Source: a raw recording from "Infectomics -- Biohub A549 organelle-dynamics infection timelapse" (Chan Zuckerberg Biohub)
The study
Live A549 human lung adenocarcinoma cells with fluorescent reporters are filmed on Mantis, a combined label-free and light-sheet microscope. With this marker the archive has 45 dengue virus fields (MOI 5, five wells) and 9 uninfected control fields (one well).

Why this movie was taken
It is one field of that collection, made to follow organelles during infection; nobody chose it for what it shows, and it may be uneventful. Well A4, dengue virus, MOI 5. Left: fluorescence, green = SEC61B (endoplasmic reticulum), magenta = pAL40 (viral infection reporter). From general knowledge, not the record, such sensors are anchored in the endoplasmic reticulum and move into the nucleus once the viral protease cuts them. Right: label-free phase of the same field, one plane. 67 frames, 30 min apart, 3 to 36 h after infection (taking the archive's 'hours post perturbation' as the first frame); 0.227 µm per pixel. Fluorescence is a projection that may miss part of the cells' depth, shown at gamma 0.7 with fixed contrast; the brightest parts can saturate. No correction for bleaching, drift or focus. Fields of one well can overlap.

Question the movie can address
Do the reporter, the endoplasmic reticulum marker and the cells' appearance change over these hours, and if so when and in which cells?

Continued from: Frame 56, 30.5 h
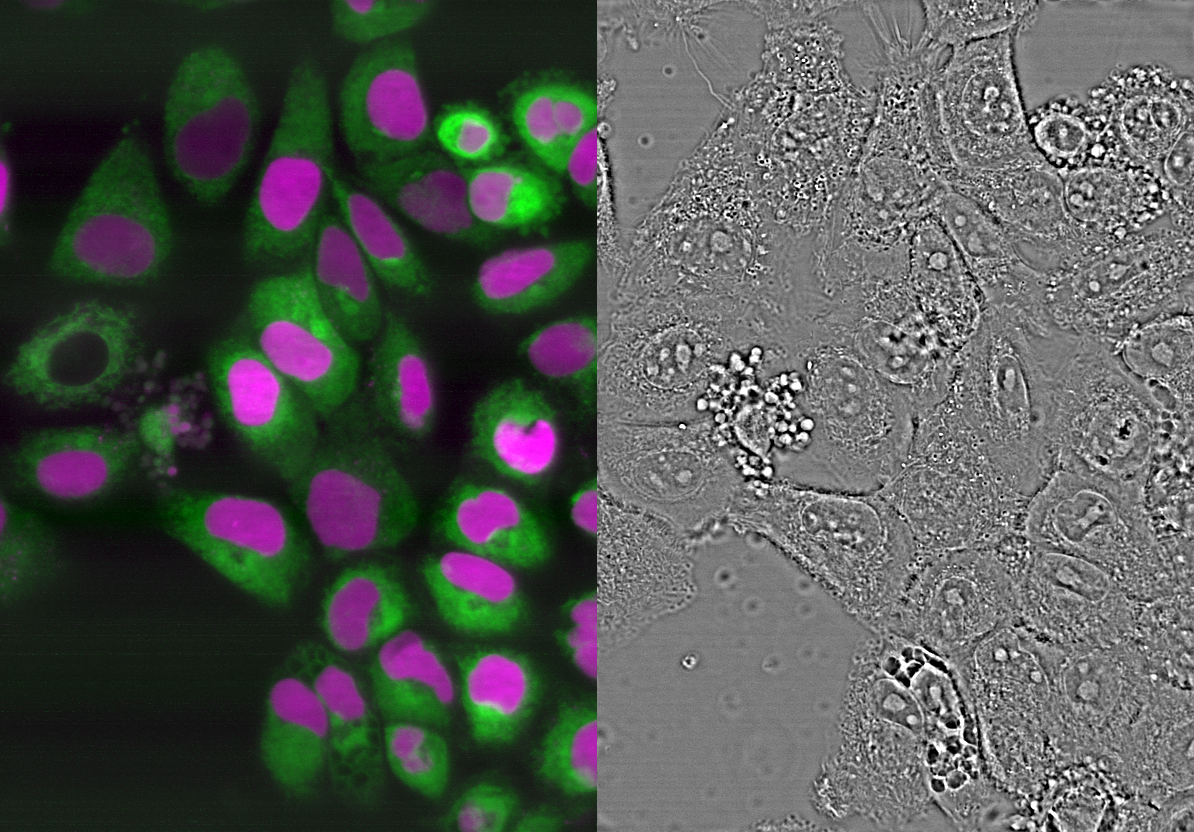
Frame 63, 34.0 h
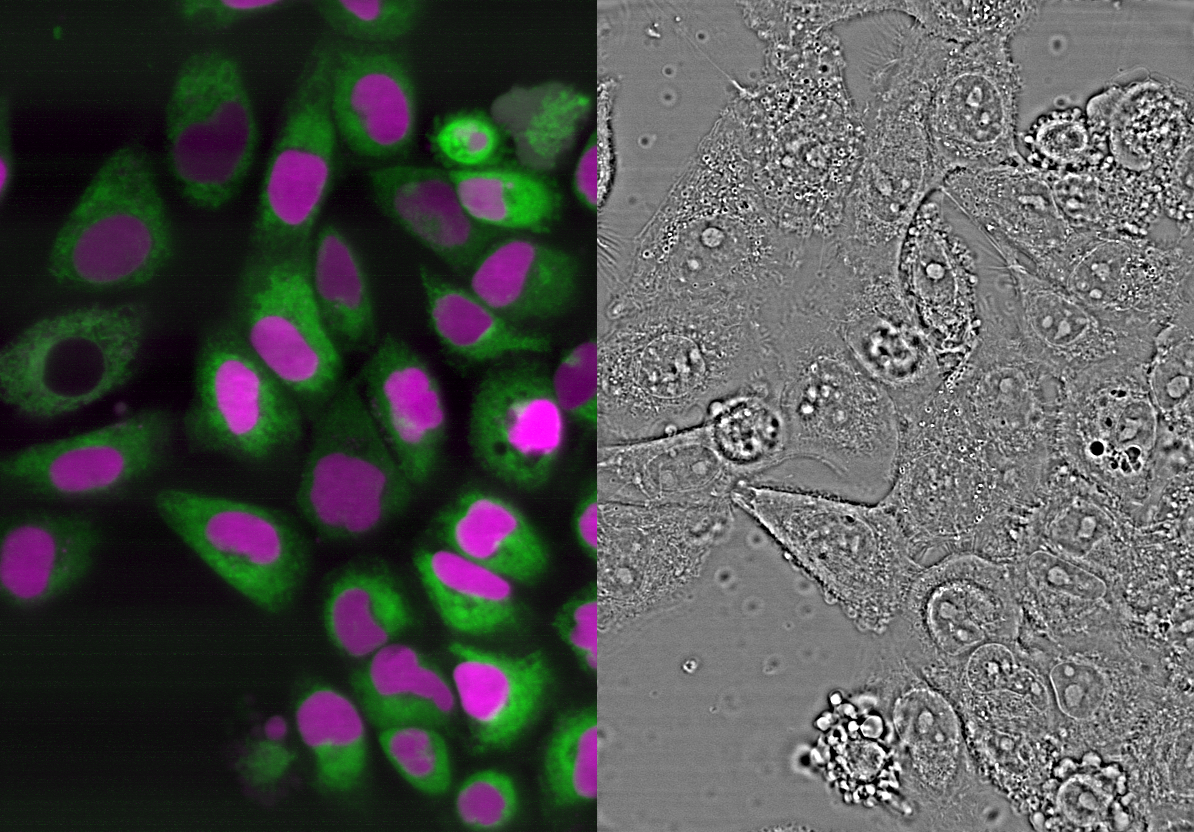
Deaths continue in cells with cleaved reporter, and they look different from one another. At the upper right, the paired-nuclei body loses both nuclear pools together by 31.0 h. Simultaneous loss favours one binucleate cell over overlapping sisters. Its SEC61B fades into granules, and a pale, swollen cloud grows beside them, suggesting membrane rupture, either necrosis or a late stage of apoptosis. In the lower cluster, the outer of the two cells in the vacuolated pair is already blebbing by 33.5 h, its nucleus reduced to a crescent, and by 34.0 h it is a remnant with a reporter fragment.

Vacuoles do not reliably predict which cell dies. In the pair, the inner cell, vacuolated since 27.5 h, survives, while the outer one, vacuolated later and less heavily, dies after its vacuoles have cleared by 33.0 h. In the elongated upper-island cell, vacuoles surround the nucleus at 31.0 to 31.5 h and clear by 32.0 h. The very bright right-margin cell's vacuoles grow and exclude SEC61B, while its nucleus shrinks by roughly a sixth, to about 110 µm², possibly condensing or squeezed by them; its reporter is too bright here to tell whether it concentrates.

No cell divides, and the left-margin nucleus still excludes reporter.

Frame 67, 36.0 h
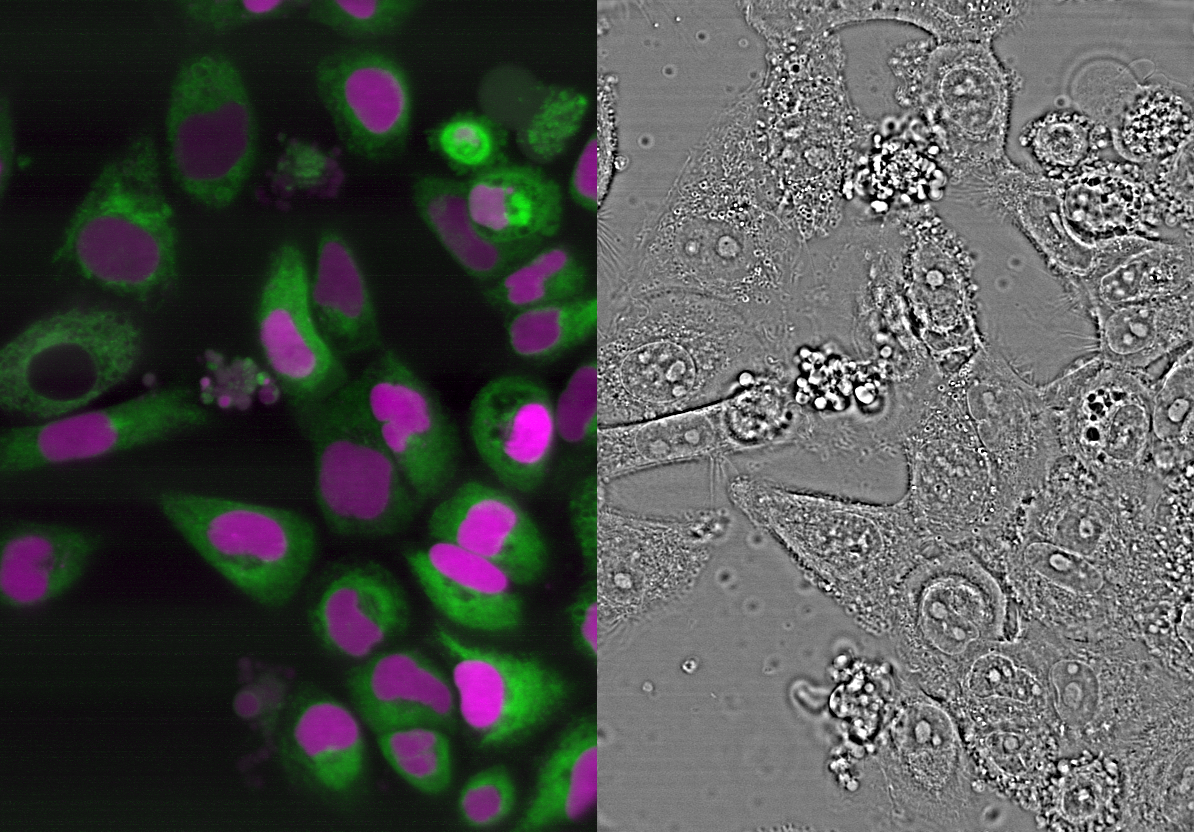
Two more cells with cleaved reporter die, each going from spread to blebbed within one 30-minute step. The cell beside the older corpses near the island's centre, apparently the sibling of the one that died at 29.0 h, has a full nuclear pool at 34.0 h and is a cluster of SEC61B beads and reporter fragments by 34.5 h; the siblings' deaths are more than five hours apart. The elongated upper-island cell, whose vacuoles cleared by 32.0 h, narrows but keeps its nucleus at 35.0 h, then collapses by 35.5 h, leaving an opening in the sheet. Both deaths are probably apoptotic.

At the upper right, a reporter-positive cell gains vacuoles by 35.0 h as SEC61B condenses into a bright knot indenting its nucleus. The knot persists, so viral or stress-driven ER reorganisation is plausible. The very bright right-margin nucleus stays near 100 to 115 µm², which argues against progressive condensation; its vacuoles recede and return.

No cell divides. The left-margin nucleus still excludes reporter and its ER stays an open mesh. Every death whose nucleus was in view struck a reporter-positive cell, consistent with viral killing, but most cells are now positive, so this cannot prove it.

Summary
Dengue builds its proteins at the ER, and the pAL40 reporter probably sits there until viral protease frees it to enter the nucleus. At 3 h the A549 cells are spread, with SEC61B mostly in a fine mesh and mostly dark nuclei. Nuclear reporter rises first in a cell near the upper right edge (by about 60% from 5.0 to 7.5 h), in several cells by 9.5 h, and in most by 15 to 18 h, as their cytoplasm loses reporter relative to SEC61B. Positive cells keep dividing: reporter disperses at mitosis and refills the daughters' nuclei, often within a frame, as an inherited soluble pool would. The last division seen here ends at 21.5 h. Vacuoles come and go from about 24 h. Deaths follow at 22.0, 25.0, 25.5, 29.0, 31.0, 33.5, 34.5 and 35.5 h. Most are abrupt collapses into blebs, probably apoptosis; the one at 31.0 h looks more like membrane rupture. One left-margin cell keeps an open ER mesh and a reporter-excluding nucleus to 36 h, although its sister turns positive by 18.5 h.

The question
Largely answered for the reporter: nuclear filling is staggered from about 7 h and levels off by 15 to 18 h (compare 3.0, 9.5, 15.5 h). Reporter-dominated area grows from 0.2% of cell area at 3 h to about 20% at 18 h, similarly in a field from another infected well, but never passes 1% in two uninfected fields, so the change follows infection. A similar sensor moves from about 8 h in other cells [PMC9640912]. The ER answer is weak. Overall SEC61B signal falls by about half in infected and uninfected fields alike, probably bleaching, and dense ER in nuclear notches is present at 3 h and in uninfected cells; only the late knot (35 to 36 h) stands out. Cell appearance changes late, with blebbed corpses from 22 h and vacuoles from 24 h; the infected fields accumulate corpses while the uninfected ones mostly stay intact. Nuclear reporter marks past cleavage, not current protease activity.

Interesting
1. Reporter-positive cells divide until 21.5 h, then none is seen to. Uninfected fields still show mitoses at 36 h, even when crowded, but in another infected well positive cells divide at about 23.5, 29 and 30.5 h. Infection may slow the cycle late; it does not set a fixed stop. Confidence: high for division, low for arrest. Test: count mitoses per cell across all fields, with a cell-cycle reporter.

2. Reporter brightness does not set the time of death. A very bright right-margin cell survives while its neighbour dies at 25.0 h, and apparent siblings die at 29.0 and 34.5 h. Vacuoles cleared hours before some deaths, but other vacuolated cells survive. Host response or viral RNA load may set the timing. Confidence: moderate, from few deaths. Test: track lineages with a caspase sensor, a caspase inhibitor and viral RNA staining.

3. Two left-margin sisters with similar reporter levels diverge: one nucleus fills by 18.5 h, the other stays dark to 36 h. The dark cell is probably uninfected or holding infection in check, and argues against a field-wide imaging effect. Confidence: high for the difference, low for its cause. Test: stain both for NS3 or double-stranded RNA, and for interferon-response proteins.

